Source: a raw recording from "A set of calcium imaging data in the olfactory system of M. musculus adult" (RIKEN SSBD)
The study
The authors use in vivo two-photon GCaMP imaging of sensory neurons, their axon terminals in glomeruli, and mitral/tufted cells, comparing activity during nasal airflow (natural breathing, artificial sniffing or continuous flow) and during odors at several dilutions.

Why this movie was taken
It is one trial of many, not chosen for what it shows. A living, tracheotomized adult mouse expresses GCaMP3 (brighter when calcium rises) in mitral/tufted cells of the olfactory bulb; that these are dendrites in glomeruli is inferred. Odor: acetophenone 1:100 (inferred from the label) for 12 s; onset about 55 s is inferred from signal timing in sampled trials of this series, not recorded. Artificial sniffing, one cycle per 0.6 s (inferred). Both panels show the same 509 x 24 µm strip, 0.66 µm per pixel, enlarged 3x. Top: fluorescence, lightly smoothed. Bottom: dF/F against the mean of 48-53 s, 4 µm blur: black no change, red +30%, yellow +80%, white +150% or more, blue -25%, cyan -50%. 264 frames, 0.106 s apart, each the mean of 3 scans, cover 48.0-75.9 s of an 81 s recording. No motion or bleaching correction; detector offset not subtracted.

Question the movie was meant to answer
Does fluorescence change along the strip around the odor exposure, and if so where, when, in which direction, and with any relation to the sniff cycle?

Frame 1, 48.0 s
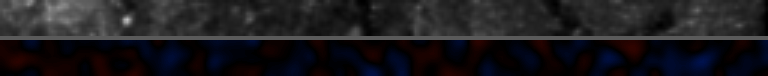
Mitral and tufted cells are the output neurons of the olfactory bulb. Each typically sends one apical dendrite into a single glomerulus, where its tuft receives input, directly or through other excitatory cells, from sensory axons that share one odorant receptor. Periglomerular and short-axon cells inhibit these tufts and connect neighbouring glomeruli, so an odor can excite some outputs and suppress others. Nasal airflow alone can also drive sensory neurons, partly through mechanical sensitivity, so artificial sniffing at about 1.7 cycles per second may impose a rhythm before any odor arrives. The trial asks how acetophenone changes calcium on top of that airflow-driven activity.

The 509 µm strip is long enough to cross several glomeruli. GCaMP3 fills a fine, mottled neuropil, as expected for packed dendritic tufts, and the darker gaps are probably vessels or unlabelled cells between them. Resting fluorescence is highest toward one end, which could mean more expression or more labelled dendrite rather than more activity.

The network is in its pre-odor state. Calcium departs from baseline only in weak, scattered patches of both signs, with no glomerulus-sized domain standing out, so this looks like noise and perhaps small ongoing fluctuations. One frame cannot reveal sniff locking.

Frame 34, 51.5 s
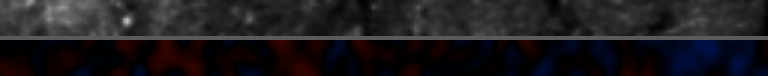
Before the inferred odor onset, one group of mitral/tufted dendrites fires a brief calcium transient: the dim-end tufts, just beyond the dark oblique band that separates them from their neighbours. GCaMP3 there is slightly raised at 48.6 s, peaks at 49.1-49.2 s about 15% above baseline across a patch about 35 µm wide, with a weaker rise over the rest of the dim end, and is nearly back by 49.7 s. The same bright puncta brighten without shifting, which argues for calcium rather than movement. Tufts sharing a glomerulus are coupled electrically and by glutamate, so this is probably a shared burst, spontaneous or started by airflow. It does not recur by 51.5 s, when this region sits about 5% below baseline, perhaps partly because the transient raised its own reference mean.

A much weaker rhythm is already running. Dendrites at the brighter end swing about 2% either way every 0.6 s, and the next two stretches swing about 1% at other points of the cycle. Airflow could drive this; in other work it excites sensory axons in about half of glomeruli (cited in PMC13116878). The tissue also shifts by less than 0.1 µm at the same pace, so movement is not excluded.

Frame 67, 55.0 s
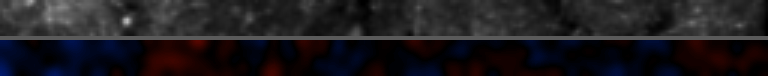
The mitral and tufted dendrites remain in their pre-odor state, and no glomerulus has begun a sustained response by 55.0 s, the inferred onset time. Odorant must still reach the epithelium, usually on an inhalation, and sensory neurons need time to transduce it, so a lack of response at this moment says nothing yet about acetophenone tuning.

The dim-end tufts that fired the early transient still fluctuate: their GCaMP3 is about 5% raised at 52.7 s, 5-7% below baseline at 53.7-53.9 s, and near or just above it at 55.0 s. Tufts next to the bright, compact structure near the brighter end are weakly raised at 52.0, 54.4 and 55.0 s, but not steadily. These slow departures have no fixed interval, so detector noise, slight tissue movement or spontaneous input could each explain them.

Under them, the bright-end tufts keep their 0.6 s rhythm, still only about 2% either way and unchanged in phase. Weak airflow-driven input or sniff-linked movement fits, and it sets the small baseline against which any odor rhythm must be judged.

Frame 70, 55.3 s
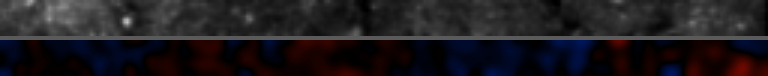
One group of mitral/tufted dendrites raises its calcium weakly again: the dim-end tufts, which fired the early transient. Their GCaMP3 is barely raised at 55.0 s, up by about 5-8% across much of the patch at 55.1 and 55.2 s, and falling by 55.3 s. By then a local increase of up to about 14% remains around one cluster of puncta, while one edge of the patch has slipped below baseline.

Persistence over several frames in the same place favours a real rise, although slight tissue movement could contribute to its patchiness. It could be a first acetophenone-driven input, but this group reached about twice this level at 49.2 s without odor, so a spontaneous or airflow-driven burst fits at least as well. Persistence or growth over later sniffs would favour odor.

Elsewhere, the weak dips across the dark oblique band and the brief mid-strip rise at 55.3 s do not exceed earlier flicker, so neither yet shows inhibition or recruitment of other glomeruli.

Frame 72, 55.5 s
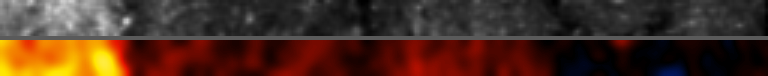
The mitral/tufted dendrites at the brighter end now fire strongly together, the first glomerulus-sized response of the trial. Their GCaMP3 is at or slightly below baseline at 55.3 s, up by roughly a fifth at 55.4 s, and about 60-90% above baseline at 55.5 s. The active domain spans at least 85 µm, runs out of the strip, and stops sharply at the bright compact structure. Existing neuropil brightens in place, so this is calcium entry rather than movement. The sharp edge suggests shared input to one glomerulus's tufts, probably acetophenone-driven and amplified by their coupling. Because odor onset was inferred from such signals, no latency can be read from it.

By 55.5 s most dendrites between this domain and the dark gap near the dimmer end are also raised, by only about a tenth to a fifth. This may be weaker recruitment or out-of-focus fluorescence, and needs to persist. Beyond the gap, the early-transient tufts have returned near baseline, weakening the odor explanation for their latest rise.

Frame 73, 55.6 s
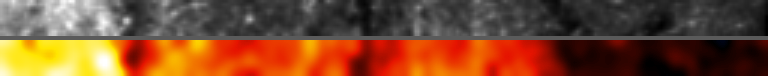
Acetophenone-like drive now spreads from one glomerulus to most of the strip: within a tenth of a second, mitral/tufted dendrites between the bright-end domain and the dark gap near the dimmer end go from weakly raised to roughly 30-60% above baseline. This stretch, nearly 300 µm long, is wider than a typical mouse glomerulus, so several are probably recruited. A narrow, weaker-responding zone beside the bright compact structure, and another at a dark mid-strip gap, divide it. Those troughs argue against the rise being only out-of-focus light from the bright end, which settles the earlier doubt in favour of real recruitment.

The bright-end tufts climb further, to about 80-150%. They led by about one frame, perhaps because stronger sensory input reaches detection sooner; the unsubtracted offset may understate responses in dimmer tissue.

Beyond the dimmer-end gap lie two more groups, the tufts just past it and, across the oblique band, the dim-end tufts of the early transient. Both are raised by only about 5%, so they may be late, weakly driven or inhibited; one frame cannot tell which. Whether this recurs each sniff remains open.

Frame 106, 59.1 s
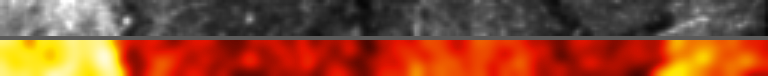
The glomeruli now separate by both time course and sniff timing while odor is presumably still on. By 56.3 s, bright-end tufts average about 140% above baseline, the stretch up to the mid-strip gap reaches 80-130%, and tufts just past the dimmer-end gap, delayed by 0.2-0.3 s, reach about 80%. The dim-end tufts build in steps about one sniff apart, to 20, 40 and 60% at 56.1, 56.7 and 57.2 s, as a thin oblique dendrite lights up.

From the first second, the bright-end tufts and the stretch between the two gaps pulse together every 0.6 s; the latter swings between roughly 35 and 70%. The stretch next to the bright end peaks about 0.25 s later in each cycle, and the dim-end tufts about 0.3 s later, nearly opposite. Scattered light from the bright end would be in phase, so these are separate inputs, perhaps with longer receptor latency or delayed by inhibition. Tufts just past the gap show no clear rhythm.

The bright end holds above 80%, whereas its neighbour and the tufts just past the gap fall to 20-30% by 58.7-59.1 s, probably through sensory adaptation, growing periglomerular inhibition or both.

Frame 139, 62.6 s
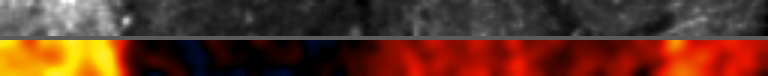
Acetophenone drive is being lost in one neighbourhood while other glomeruli keep pulsing with the sniff cycle. Between the bright compact structure and the mid-strip gap, about 150 µm of mitral/tufted dendrites fall from 20-25% above baseline at 59.6 s to about 10% by 60.3 s and baseline by 61.7 s. Their late-phase pulses shrink with them and are lost in the flicker after about 61 s.

The bright-end tufts fire every 0.6 s throughout, with peaks near 105-115% and troughs near 70-85%, and the stretch between the two gaps swings with them between about 20-30% and 45-55%. Odor delivery has therefore not failed. The border at the mid-strip gap strengthens the case for separate glomeruli. The dim-end tufts drop from 55% to about 20% by 61.1 s, regain 40% by 62.0 s, and still peak about half a cycle late. Tufts just past the dimmer-end gap rise briefly at 60.3-60.5 s, without a sniff rhythm.

Sensory adaptation, which can dominate with prolonged odor (PMC4585128), or circuit adaptation within the bulb (PMC8474650) could explain the loss. Lateral inhibition from the bright end is also possible, though strong lateral inhibition is scarce (PMC6367436).

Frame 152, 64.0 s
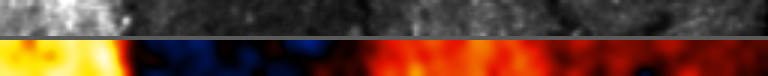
Two groups of mitral/tufted dendrites keep a shared rhythm that fits sniff-paced odor delivery. Calcium in the bright-end tufts and the stretch between the two gaps is low together at 62.6, 63.3 and 63.8 s, and high at 62.8, 63.5 and 64.0-64.1 s. The stretch between the gaps swings from roughly 20% to 40-45%, and the bright-end tufts from about 60-80% to 80-120%. Troughs 0.6 s apart match the inferred cycle, although no sniff trace confirms the phase. Puncta stay in place and neighbouring stretches do not follow the rhythm, which argues against movement. GCaMP3's slow decay probably blunts larger swings in firing.

The dim-end tufts pulse at the opposite phase: they peak near 35% at 62.5-62.6 and 63.2 s, when the other groups are low, and dip between. Their peak at 63.8 s is weaker, near 20%, and they are down to about 15% at 64.0 s, perhaps through local inhibition or fading input. The silenced neighbourhood dips slightly below baseline, still too weakly to show suppression.

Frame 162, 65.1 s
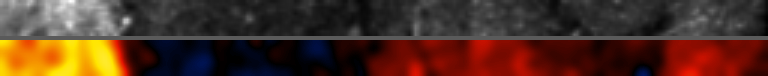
The dim-end tufts continue their sniff-paced rhythm out of phase with the other two groups. Their calcium is lowest at 64.1 s, about 10% above baseline, rises to 20-25% by 64.5 s, eases to about 16% by 64.7 s and recovers to about 20% at 65.0 s. The stretch between the two gaps does nearly the opposite, peaking at 64.1 and 64.6-64.7 s with troughs at 64.4 and 65.1 s, and the bright-end tufts follow it. Earlier studies find that output neurons differ in sniff phase, tufted cells tending to fire early in the cycle and mitral cells late (discussed in PMC6367436), and that glutamate reaching their dendrites varies in latency between glomeruli (PMC8059884). Either could set this lag.

The thin oblique dendrite and the surrounding tufts rise and fall together, and the tissue shifts sideways by less than 0.1 µm at this pace, so a focus shift is a less likely cause, though it cannot be excluded. Tufts just past the dimmer-end gap weaken from about 15% to 6%, exposing a border with the dim end. The silenced neighbourhood is unchanged.

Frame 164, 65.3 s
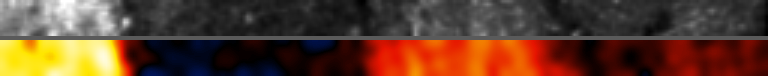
Another sniff-paced burst arrives, with the same division of timing between glomeruli. Mitral/tufted dendrites between the two gaps more than double their response in 0.2 s, from about 16% above baseline to 40-50%. Bright-end tufts climb to about 80-130%. The trough at 65.1 s and this rebound extend the rhythm of about 0.6 s by another cycle. So steep a rise probably reflects synchronized firing as a new odor pulse reaches the sensory axons, with calcium probably entering the tufts through voltage-gated channels and NMDA receptors.

Within that stretch, tufts bordering the mid-strip gap respond less strongly but rise in the same frames, so one input probably paces the whole group.

Dim-end tufts fall from about 20% to 13% in the same frames, strengthening the out-of-phase reading; their firing has probably slowed, through later-arriving input or inhibition. A small focus shift remains possible. The silenced neighbourhood stays near or slightly below baseline, with no sniff-linked rise.

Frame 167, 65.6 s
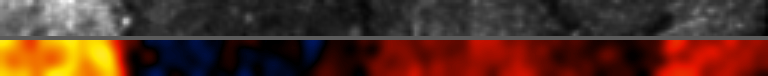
The sniff-paced burst ends in two glomerular groups as the dim-end tufts begin theirs. Calcium in the stretch between the two gaps falls steadily from about 40-50% above baseline to roughly 20% by 65.6 s, so its mitral/tufted cells have probably nearly stopped firing, leaving pumps and exchangers to clear calcium. Bright-end tufts ease less, to about 60-100%, holding highest beside the bright compact structure; slow GCaMP3 decay or continued firing could keep them raised.

The dim-end tufts step up mainly between 65.4 and 65.5 s, to about 30%, while the others fall. This lag of roughly 0.2 s behind the peak between the gaps repeats the out-of-phase pattern, consistent with later sensory input or release from inhibition. The oblique dendrite brightens again with this rise, so a cyclic focus shift still cannot be excluded.

In the silenced neighbourhood, one patch stays slightly below baseline in every frame, which favours mild suppression, though bleaching or drift could do the same.

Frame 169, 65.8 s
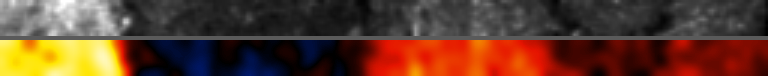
The next sniff-paced burst recruits the same two glomerular groups, with the bright-end tufts leading again. Their calcium is already climbing at 65.7 s and reaches about 80-130% above baseline by 65.8 s. Mitral/tufted dendrites between the two gaps barely rise until 65.7 s, apart from one thin upright process, then jump from about 20% to 35-50% in one frame. This comes about 0.6 s after the last upswing, matching the inferred cycle, and supports repeated odor pulses driving synchronized firing. Tufts bordering the mid-strip gap again rise in step with their neighbours.

The dim-end tufts fall from about 25% to 16%, keeping the opposite phase. Their calcium starts down at 65.7 s while the oblique dendrite is still distinct, which slightly weakens the focus-shift explanation. Later input or inhibition remains plausible.

The silenced neighbourhood again shows no sniff-linked rise, and its weak dips shift position.

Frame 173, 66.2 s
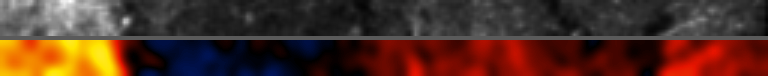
The burst ends in the same order as in the previous cycle: mitral/tufted dendrites between the two gaps lose calcium before the dim-end tufts regain it. The first group stays near 40% above baseline through 65.9 s, then falls to about 15-20% by 66.2 s, with the bright-end tufts easing to about 60-80%. Firing has probably slowed as the odor pulse passes, leaving calcium clearance and GCaMP3 decay to shape the fall.

The dim-end tufts stay near 15% until 66.1 s, then step up to 20-25% at 66.2 s, roughly 0.7 s after their last step. This repeat supports a consistent late phase. However, the oblique dendrite already begins to brighten at 66.1 s, before most surrounding tufts rise; that cell may fire earlier, or a sniff-linked focus shift may contribute.

In the silenced neighbourhood, one patch toward the compact structure stays slightly below baseline in every frame, so not all its dips wander. Mild suppression remains possible, but so does slow bleaching or drift.

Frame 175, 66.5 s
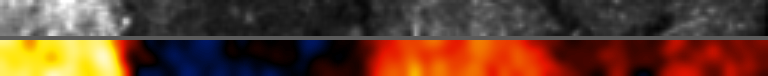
Another odor pulse probably reaches the two in-phase glomerular groups. Mitral/tufted dendrites between the two gaps climb from about 15-20% above baseline at 66.2 s to 40-50% by 66.4-66.5 s, while the bright-end tufts rise to about 80-130%. This upswing comes 0.6-0.7 s after the last, extending the sniff-paced rhythm by a cycle. The peaks also stay similar, so these tufts show little further adaptation from one burst to the next.

The thin upright process again rises more than its neighbours, as in the previous burst. It may be a dendrite of a cell with stronger drive or a lower firing threshold, although less out-of-focus dilution could have the same effect.

The dim-end tufts do not follow this burst: they level off near 20% rather than falling, so their opposite phase is blurred in this cycle. Their oblique dendrite dims while the patch holds its level, so that cell may be tiring or inhibited on its own, or have shifted slightly in focus. The tufts just past the dimmer-end gap edge up from about 10% to 15%, and the silenced neighbourhood still shows no sniff-linked rise.

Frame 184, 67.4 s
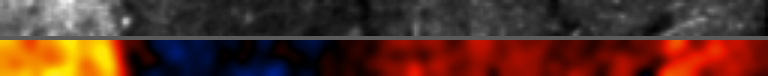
The two in-phase glomerular groups complete another full sniff-paced burst, but the dim-end tufts give only a weak one in their turn. Mitral/tufted dendrites between the two gaps fall from 40-50% above baseline to about 20% by 66.9 s, return to about 40% at 67.1 s, then fall to 15-20% by 67.4 s; the bright-end tufts follow. Peaks 0.6 s apart at similar height suggest odor pulses continue to at least 67.1 s, around the inferred offset.

The dim-end tufts barely rise above 20% at 66.8 s, dip to 10-15% at 67.0-67.1 s, then climb to about 25-30% at 67.3-67.4 s. The weak rise still comes on time, so their late phase holds while their burst size varies. Weak input or inhibition may have limited one burst, and release from it could explain the stronger next one. The oblique dendrite brightens with both rises, which fits firing, though a focus shift remains possible.

The silenced neighbourhood still shows no rhythm.

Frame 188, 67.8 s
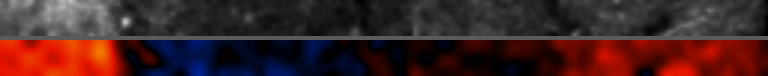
The two in-phase glomerular groups fail to fire their next full burst, so acetophenone drive has probably stopped or fallen sharply. After the peak at 67.1 s, the next upswing was due by about 67.6-67.7 s. Instead, mitral/tufted dendrites between the two gaps pause near 13% above baseline at 67.5-67.6 s and then drop to about 3% by 67.8 s, well below their recent between-burst troughs. The bright-end tufts do the same, pausing near 50% and falling to about 35%. The brief pause may be the remnant of a burst driven by much less odorant. This fits the inferred offset near 67 s: firing slows, and calcium clearance and GCaMP3 decay shape the fall. If artificial sniffing continues, the rhythm depended mainly on odor rather than airflow, though one weak cycle is thin evidence.

The dim-end tufts ease only to about 18%, and the tufts just past the dimmer-end gap edge up to about 17%. Late input or release from inhibition could sustain them.

In the silenced neighbourhood, weak dips now reach towards the mid-strip gap, perhaps reflecting lingering inhibition, loss of scattered light from its dimming neighbours, bleaching or drift.

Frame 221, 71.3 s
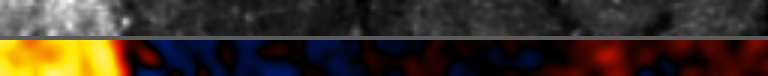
The two glomerular groups that burst together during odor now part ways: the bright-end tufts resume sniff-paced bursts, while their former partner falls silent. Bright-end calcium bottoms near 20% above baseline at 68.0 s, jumps to about 65% by 68.4 s, and then peaks near 80% and falls to about 50% every 0.6 s through 71.3 s. Mitral/tufted dendrites between the two gaps reach baseline by 68.0 s and stay near or slightly below it, with a ripple of only 1-2%, about its size before odor.

Before odor, airflow moved the bright-end signal by only about 2% either way; it now swings by about 13%. Ordinary airflow is therefore too weak an explanation, and odorant lingering in the nose or tubing, pulsed by each sniff onto sensitive receptors, fits best. Sensory neurons or tufts left more excitable by the odor could also turn airflow into larger bursts. Self-sustained tuft firing alone would not keep the cycle.

The dim-end tufts linger near 15-20% until 70.0 s, then drop to about 5% by 70.5 s, while one cluster past the dimmer-end gap wavers between 5 and 20%. The silenced neighbourhood stays about 4% below baseline, compatible with mild suppression, bleaching or drift.

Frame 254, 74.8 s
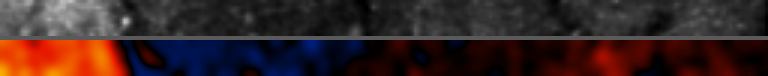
The bright-end glomerulus gradually winds down while still bursting with every sniff cycle. Its mitral/tufted dendrites peak every 0.6 s, at nearly 80% above baseline up to 72.0 s and then at about 70, 65 and 58% by 74.3 s; the troughs sink from about 48% to 30%. The whole domain declines together behind its sharp border. Each burst also falls within about 0.3 s, so GCaMP3 decay cannot explain a decline over seconds; weaker sniff-paced drive can, most simply as lingering odorant clears. Adaptation of the sensory neurons is an alternative.

The silenced neighbourhood lies about 5% below baseline, and this stops near the mid-strip gap, beyond which dendrites sit within about 2% of baseline. That border makes uniform bleaching unlikely as the only cause. Local suppression, loss of an earlier airflow-driven input, or local bleaching or drift remain possible.

Past the dimmer-end gap, one cluster stays raised at roughly 10-20%, so its cells may keep firing. The dim-end tufts flicker between 0 and 17% without a clear rhythm.

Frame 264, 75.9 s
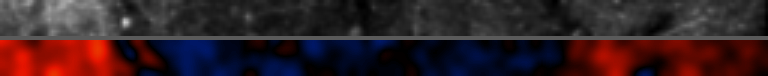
The bright-end glomerulus still follows the sniff-cycle rhythm as its response fades. Calcium in its mitral/tufted dendrites peaks near 48% above baseline at 74.9 s, falls to about 25% at 75.2 s, rebounds to about 43% at 75.5-75.6 s and falls again to about 24% by 75.9 s. The 0.6 s cycle persists to the end of the clip, so lingering odorant, probably pulsed by airflow, fits better than self-sustained tuft firing alone.

Tufts just past the dimmer-end gap dip from about 13% to 3% at 75.3 s and regain about 14% by 75.9 s, while dim-end tufts rise to about 15% from 75.1 s. Neither change follows the bright-end rhythm, so these are probably separate, irregular inputs, although a small focus shift could contribute to both.

The stretch between the gaps wavers between baseline and about 5% below it. The mid-strip border is therefore hard to see at 75.9 s, which weakens the case for local suppression in the silenced neighbourhood; withdrawal of baseline drive, bleaching or drift remains possible.

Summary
Mitral and tufted cells extend apical dendrites into glomeruli, where receptor-specific sensory axons excite them and local interneurons shape timing and gain. GCaMP3 reports the resulting dendritic calcium. Before odor, these dendrites showed weak fluctuations, one brief dim-end transient at 49.2 s and a rhythm of about 2% at the bright end. From 55.4 s the bright-end domain rose, and by 55.6 s most of the strip had followed, probably several glomeruli; the tufts past the dimmer-end gap joined by 56.0 s, and the dim end built up in sniff-sized steps to 57.2 s. From the first second, the bright end and the stretch between the gaps pulsed together every 0.6 s. The neighbourhood beside the bright end peaked about 0.25 s later in the cycle, adapted and reached baseline by 61.7 s; the dim-end tufts peaked nearly half a cycle late. After 67.1 s the next burst was only a remnant, and the stretch between the gaps was at baseline by 68.0 s. The bright end fell to about 20%, then resumed sniff-paced bursts that peaked near 80% until 72.0 s and faded to 24-48% by 74.9-75.9 s.

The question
Yes, with limits. Calcium rises across most of the strip from 55.4-55.6 s (frames at 55.5 and 55.6 s) and separates into domains with sharp borders (65.3 and 66.5 s). In three repeat trials the same domains respond in the same order. Onset varies from 55.2 to 56.3 s, but the stretch between the gaps always stops about 12 s later, which ties the response to the odor period. Increases dominate. Decreases are about 5%, mainly in the neighbourhood that lost its response; they recur in every trial and could reflect suppression, lost airflow drive, local bleaching or drift. A 0.60 s rhythm is clear in two domains from onset, and at the bright end also after offset. A weak one precedes odor in all four trials; airflow or movement below 0.1 µm could cause it. Without a sniff trace, phase relative to inhalation is unknown, and without valve times and blank trials latency and causation are not directly shown.

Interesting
1. Calcium in the dim-end tufts peaks about 0.3 s after that in the bright end, nearly opposite, for example at 57.2, 63.2 and 65.5 s, and does so in all four trials during the first seven seconds of odor. Later it is weaker and less regular. Later sensory input, inhibition or a larger share of late-firing mitral cells could set this phase. Confidence in the lag is high and in its cause low; lateral movement is tiny, but a focus shift is not excluded. A static red marker, a sniff trace and sensory-axon imaging would test it.

2. Bright-end tufts nearly stop at 68.0 s, then burst with the sniff cycle for eight more seconds, with swings of about 13% against 2% before odor; their in-phase partners stay silent. All four trials show this. Lingering odorant acting on sensitive receptors fits best; an odor-induced gain in airflow sensitivity is an alternative. Measuring odorant clearance, flushing the nose and imaging sensory terminals would separate these.

3. One neighbourhood responded at 80-130% at 56.3 s, then fell silent by 61.7 s beside a still-active domain, in every trial. Prolonged odor can reduce peripheral input (PMC4585128), the bulb itself can adapt (PMC8474650), and strong lateral inhibition is scarce but present (PMC6367436). The loss is clear, the mechanism uncertain. Imaging its sensory terminals, lowering odor concentration and locally blocking GABA receptors would help decide.

